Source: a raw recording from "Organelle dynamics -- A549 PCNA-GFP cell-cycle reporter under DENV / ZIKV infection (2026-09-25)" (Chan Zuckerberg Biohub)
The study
Live A549 human lung adenocarcinoma cells, endogenously tagged with PCNA-GFP, were left uninfected (well C2) or infected with dengue (C3) or Zika virus (C4), both at MOI 5, and imaged in 3D on a correlative label-free and light-sheet microscope. Each condition has 33 fields in one well; 70,000 cells were seeded per well.

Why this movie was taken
It is one dengue field from a collection made to follow a cell-cycle reporter and cell morphology during infection; it was not chosen for what it shows and may be uneventful. Left: PCNA-GFP fluorescence (white), a reporter of S-phase DNA replication foci. Right: label-free phase of the same field, one plane. No channel reports which cells are infected. 91 frames, 30 min apart, from 3 to 48 h after infection; infection precedes the first frame. 0.227 µm per pixel. The fluorescence is a projection that may not span the cells' whole depth, shown at gamma 0.55 with fixed contrast; the brightest parts can saturate. Bleaching, drift and focus are uncorrected. Fields of one well can overlap, so they are not independent replicates.

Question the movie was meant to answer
How, if at all, do the PCNA-GFP signal, cell division and cell morphology change over time in a culture exposed to dengue virus?

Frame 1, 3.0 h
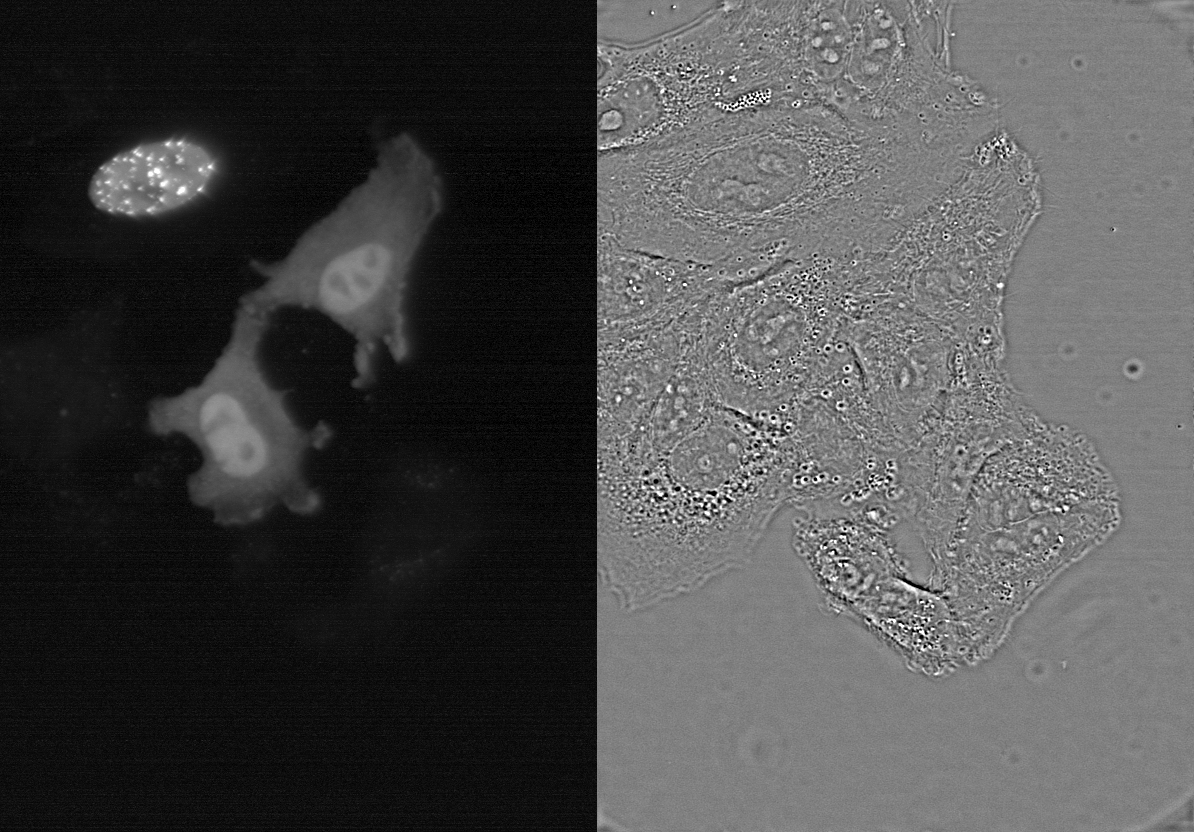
These A549 cells are an epithelial carcinoma line growing as a flat island, with bare substrate at its edge for spreading and migration. PCNA is the sliding clamp that holds DNA polymerases on their template. It is diffuse in the nucleus in G1 and G2, and gathers into foci at replication sites in S phase. Dengue, an RNA virus, copies its genome on remodelled ER membranes in the cytoplasm, so any effect on PCNA would be indirect, through cell-cycle control, stress or death.

At 3 h, one large, flat cell is replicating its DNA: its PCNA is concentrated in discrete, fairly coarse foci, several along the nuclear rim, suggesting mid-to-late S phase. Two other cells hold diffuse nuclear PCNA that spares the nucleoli, so they are probably in G1 or G2. They also show unusually clear cytoplasmic signal; they may be sisters or share a tagging variant. The lower one has a lobed nucleus or two overlapping nuclei.

Most neighbours seen in phase have little detectable PCNA-GFP, probably because tagging or expression is uneven, so their cycle stage is unreadable. Cells are spread, with intact nuclei and nucleoli; some are packed with droplets or vesicles. None is visibly rounded for mitosis, and nothing here identifies infection.

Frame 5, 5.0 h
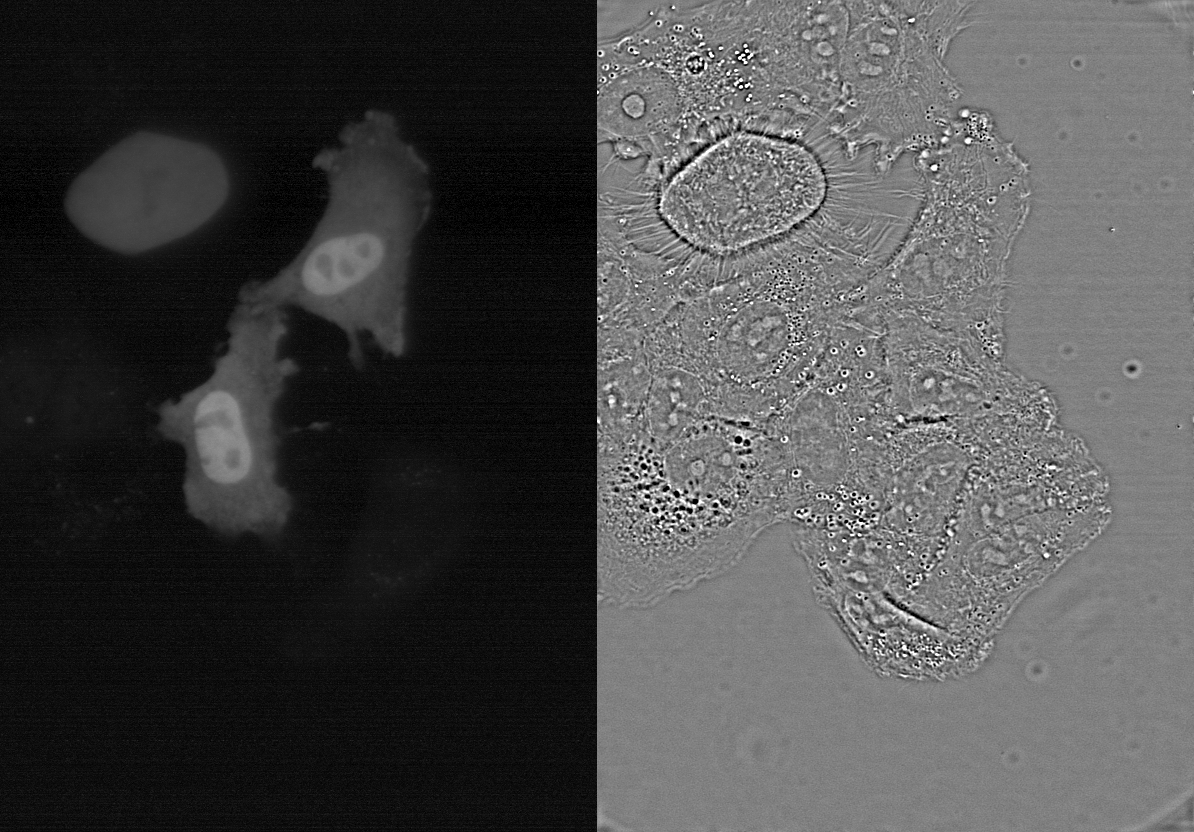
The large replicating cell has finished S phase, passed through G2 and entered mitosis. Its PCNA foci almost vanish by 3.5 h, as the clamps are unloaded from finished DNA, leaving diffuse nuclear PCNA that spares the nucleoli through 4.5 h. By 5.0 h the nuclear envelope has broken down: PCNA fills the whole rounded cell, dimmer probably because it is diluted into a larger volume, and the nucleoli are gone in phase. Retraction fibres still tether the cell to its former footprint. A faint darker central band may be condensed chromosomes excluding PCNA, but the stage is unresolved.

The earlier foci were therefore very late S phase, and G2 lasted only about 1–1.5 h, which is short. This shows no early block in this cell, whose infection status is unknown.

The two other PCNA-positive cells form no foci. The lower one withdraws side processes, and its nucleus smooths into a single oval, making two overlapping nuclei less likely.

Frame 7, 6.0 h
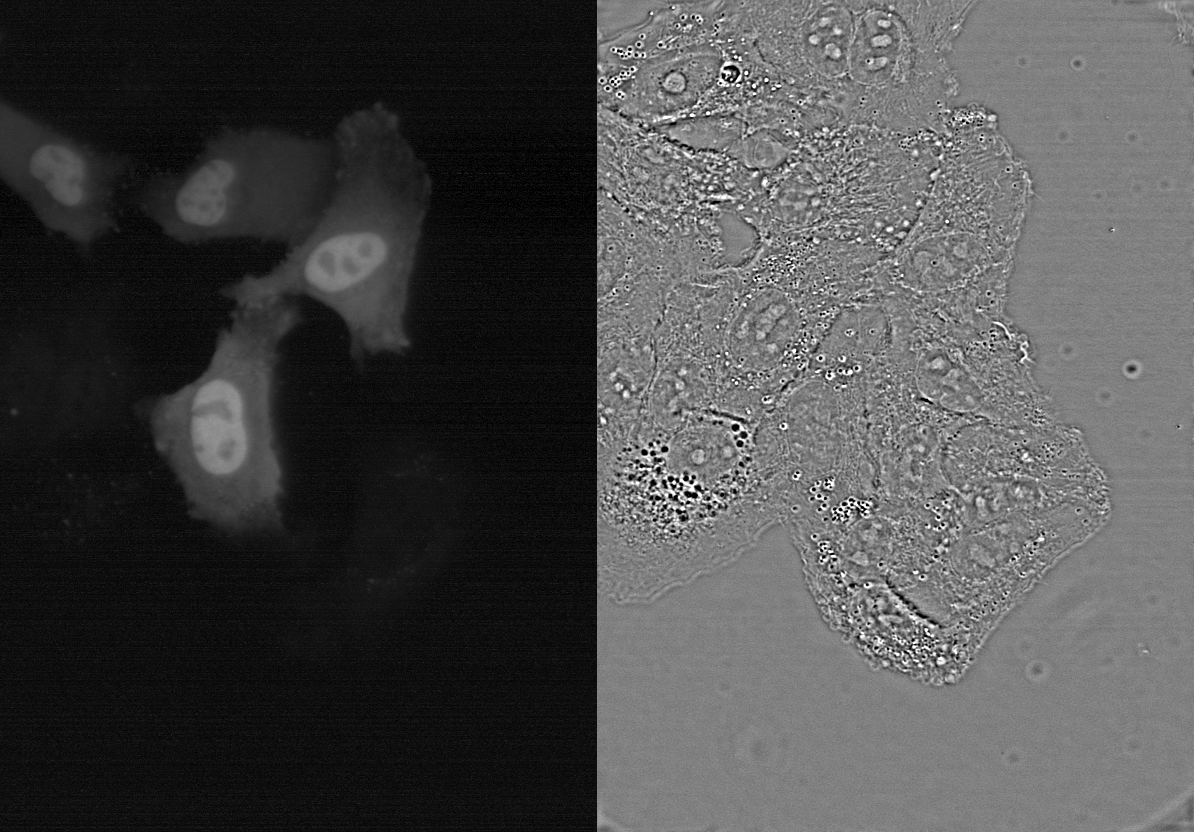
The rounded cell has completed mitosis, and its two daughters are re-entering interphase. Between 5.0 and 5.5 h it has cleaved into two rounded cells, at most an hour after its last intact-nucleus frame, so there was no prolonged mitotic arrest. The daughters lie on either side of the earlier dark central band, supporting a metaphase plate. PCNA is already slightly enriched in each re-forming nucleus, as expected once envelopes reseal and nuclear import resumes.

By 6.0 h both daughters have flattened and spread apart, probably by rebuilding adhesions and actin-driven protrusions, leaving a small gap between them. Their irregular, indented nuclei now hold clear PCNA with nucleolus-like exclusions and no foci, fitting early G1. Much PCNA is still cytoplasmic, probably because import is incomplete.

The two older PCNA-positive cells share this pattern and still lack foci, which is compatible with G1, though nothing shows that they are sisters. Division here does not show whether dengue is present or harmless.

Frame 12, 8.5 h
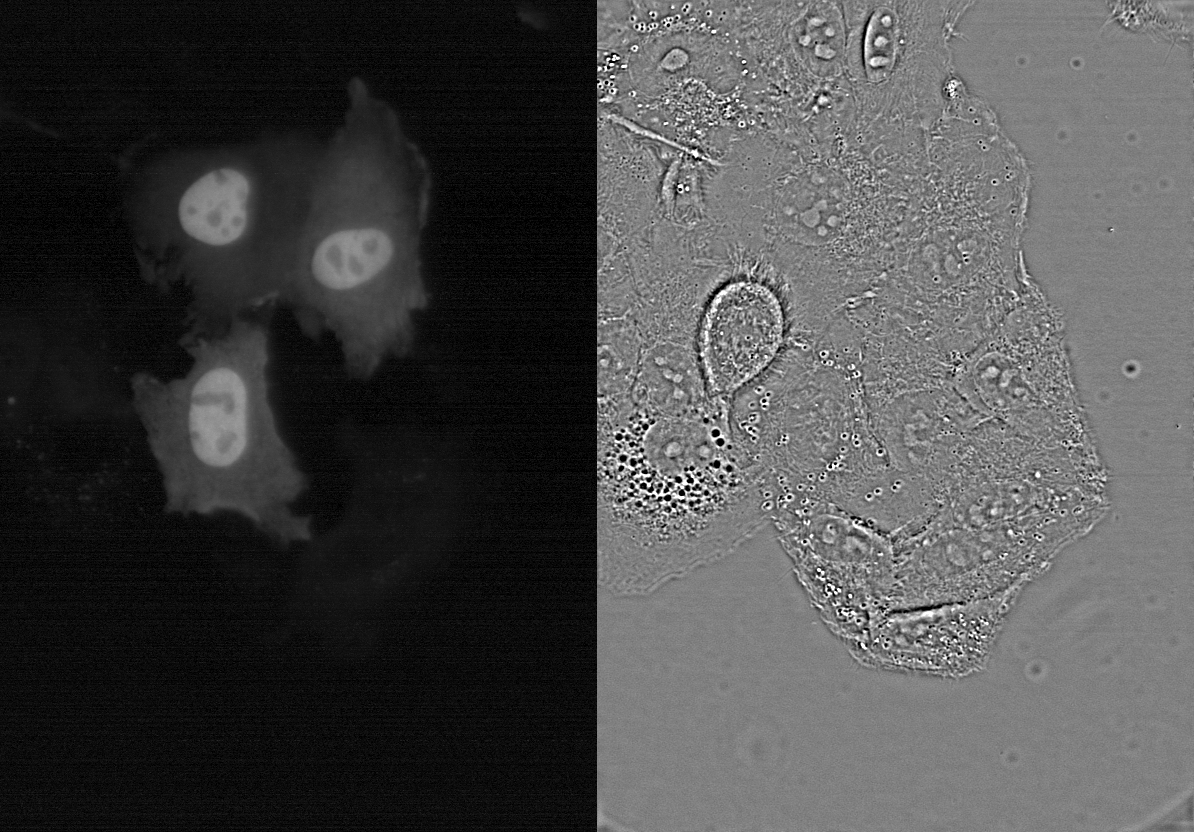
The PCNA-positive daughter that stays in view is maturing in G1. Its nucleus swells from small and indented to larger and rounder, and nuclear PCNA brightens as cytoplasmic signal fades, fitting continued nuclear import as chromatin decondenses. No foci appear, so replication has not visibly begun. Its sister migrates out of the field by about 8 h, probably leaving a thin trailing process.

The two older PCNA-positive cells also lack foci but keep strong cytoplasmic PCNA, so they are not simply passing through the same few hours of early G1. A longer G1, quiescence or a difference in expression could hold more PCNA in the cytoplasm.

A neighbour without detectable PCNA-GFP, beside the droplet-rich cell, rounds up abruptly between 8.0 and 8.5 h. Its nucleoli had already become indistinct, and retraction fibres now anchor its edge, so it is probably entering mitosis. Chromosomes are unresolved, and rounding from stress or early death remains possible until it divides or blebs.

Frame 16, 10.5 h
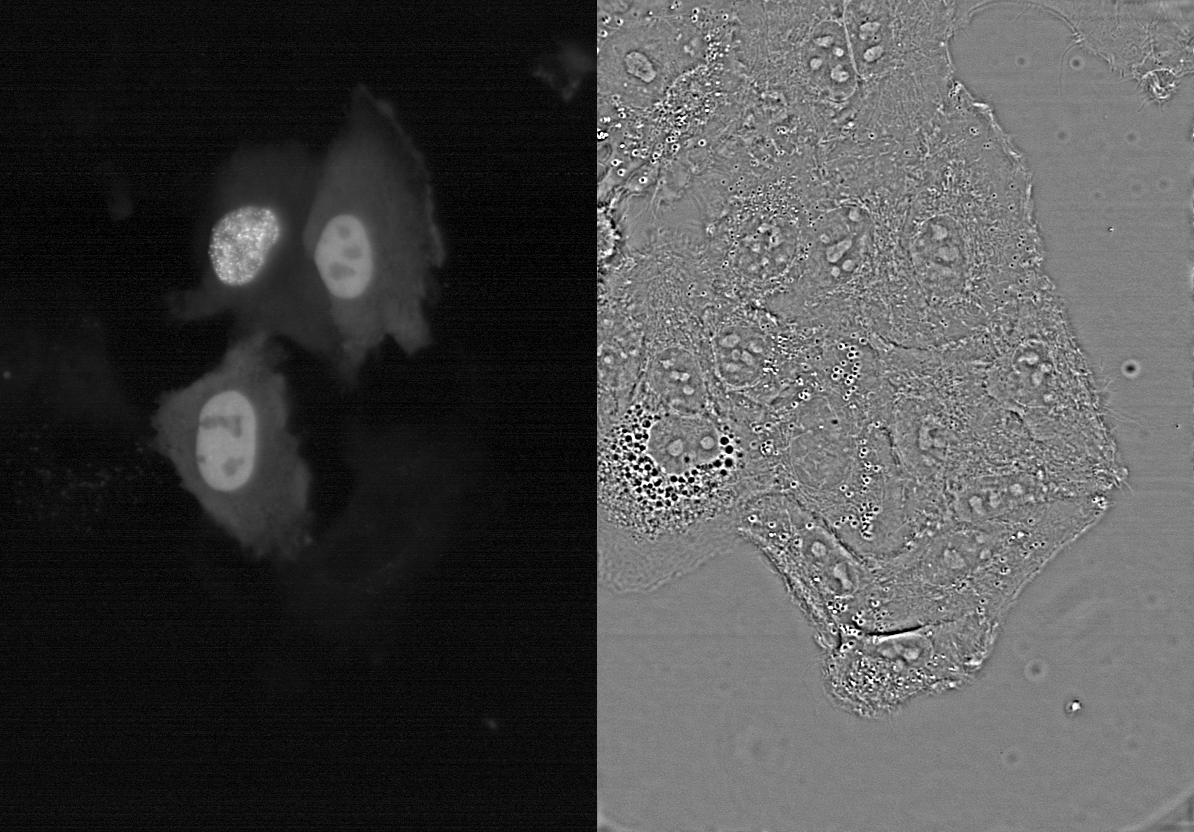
The PCNA-positive daughter has crossed from G1 into S phase. Its nuclear PCNA is mostly smooth through 9.5 h and faintly speckled at 10.0 h. By 10.5 h it has gathered into many fine, bright foci throughout the nucleus, the pattern of early S, when many euchromatic origins fire and clamps are loaded onto new DNA. Born around 5.5 h, this cell spent only about 4.5–5 h in G1, so it shows no G1 block; its infection status remains unknown.

The two older PCNA-positive cells still lack foci after 7.5 h of imaging. A G2 that long would be unusual beside the mother cell's 1–1.5 h, so a long G1 or quiescence now seems likelier.

The rounded neighbour was indeed in mitosis. It has flattened by 9.0 h, and by 9.5 h two nuclei lie near its former position, each with visible nucleoli by 10.5 h. Cytokinesis fell between frames, but this outcome argues against rounding from death.

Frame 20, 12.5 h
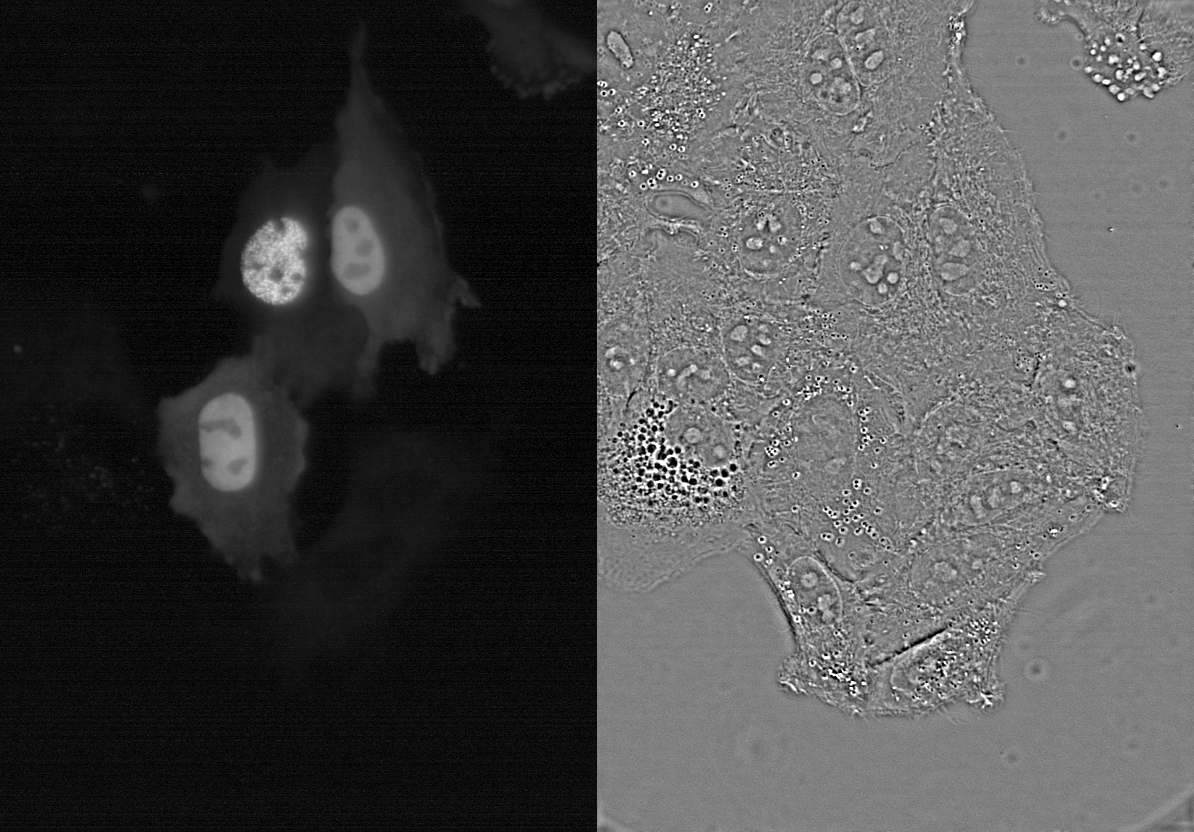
The PCNA-positive daughter is pressing on through early S phase. Its fine foci are brightest at about 11.0 h, then stand out less sharply as nuclear PCNA becomes crowded with more, finer foci by 12.5 h, while the nucleoli remain dark holes. More clamps are probably being spread over further euchromatic origins. The foci have not moved to the nuclear rim or nucleolar borders, where late-replicating heterochromatin usually lies, so mid-to-late S has not clearly begun. At least 2 h of ongoing replication argues against an S-phase entry block in this cell.

The daughter also withdraws its trailing process by about 11.5 h and moves toward the upper of the two older PCNA-positive cells. That neighbour narrows and draws out a long, thin extension along the island margin, probably through polarised adhesion and contraction. Both older cells still lack foci after 9.5 h, further favouring a long G1 or quiescence.

At the upper outer corner, weakly PCNA-positive cells with blebbed edges appear from about 11.5 h. They may be respreading after a division out of view, or migrating in. No cell fully in view rounds up or dies, and infection remains unidentifiable.

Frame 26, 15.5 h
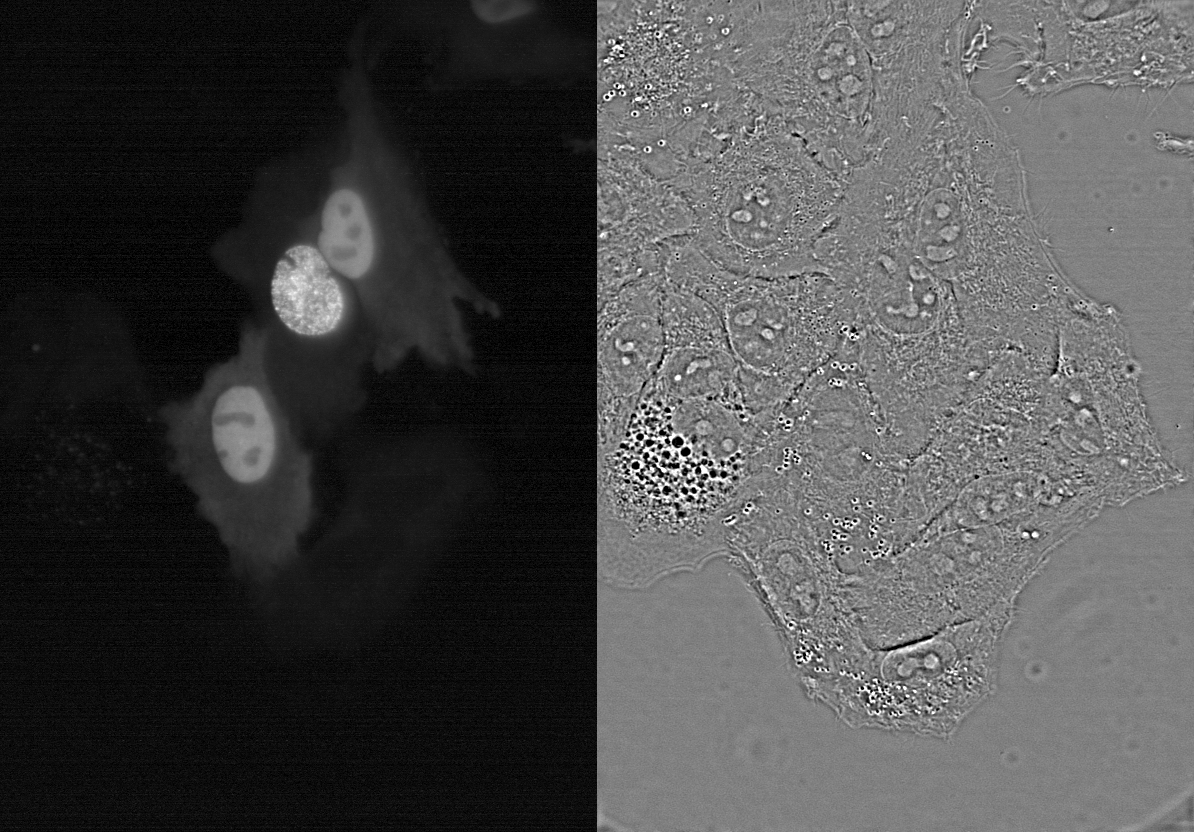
The PCNA-positive daughter is still replicating its DNA, at least 5 h after its foci first appeared, and is probably shifting from early toward mid S phase. Between 12.5 and 15.5 h its foci become a more even, fine granularity across a slightly rounder nucleus, and most of the nucleolus-shaped gaps in PCNA fill in. Phase still shows nucleoli, so they have not disassembled. Replication may be spreading into chromatin around them, though foci above or below could hide the gaps in projection. The coarse rim foci of the mother's very late S phase have not appeared.

The daughter's nucleus also comes up against that of the upper older cell, whose PCNA stays smooth, as does the lower cell's. Without foci for 12.5 h, both remain best explained by long G1 or quiescence.

A weakly PCNA-positive cell moves in at the island's upper edge, while marginal cells keep protruding. No mitosis or death is evident, and infection remains unreadable.

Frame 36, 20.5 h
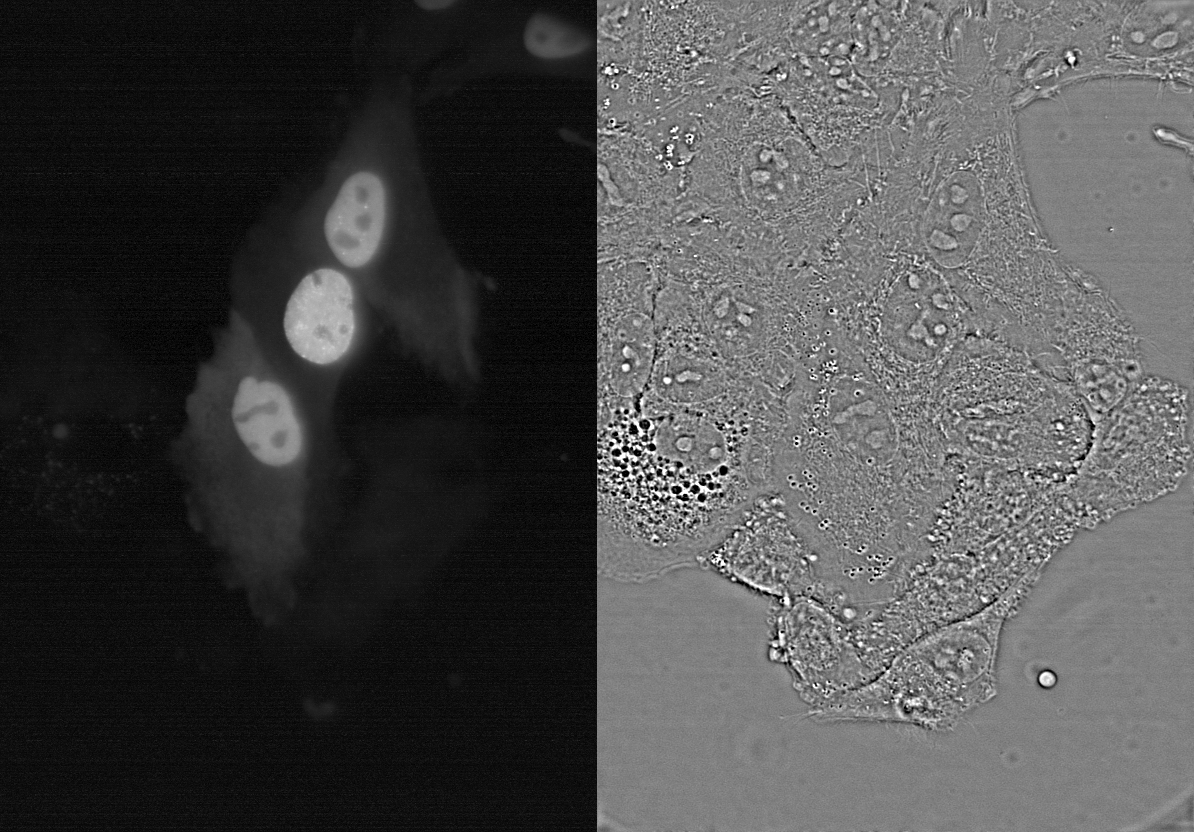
The PCNA-positive daughter is finishing replication. Its foci coarsen into fewer, brighter spots by 18.0 h, as expected in later S phase, then collapse between 18.5 and 19.0 h. PCNA becomes nearly smooth and nucleolar gaps return, fitting unloading of most clamps after roughly 8-8.5 h of S. A few faint spots persist to 20.5 h, so the cell is at the very end of S or in G2.

The island is meanwhile dividing. A cell on the side margin rounds at 18.0 h and has cleaved by 18.5 h. An upper-island cell contracts on retraction fibres at 18.5 h, and granular, respreading cells occupy its place by 19.5 h. Near the tip, a rounded cell cleaves between 19.5 and 20.0 h, while a blebbing pair resembling cytokinesis flattens by 20.0 h. Most have respread as granular cells by 20.5 h, though not every daughter can be traced. Three rounded cells briefly show weak, cell-wide PCNA at 19.5 h, so some apparently negative neighbours do carry the tag. The clustering may be chance or kinship and does not reveal infection.

The upper older cell has a few new nuclear specks at 20.5 h, possibly S entry or repair. The lower cell's nucleus becomes indented but stays focus-free.

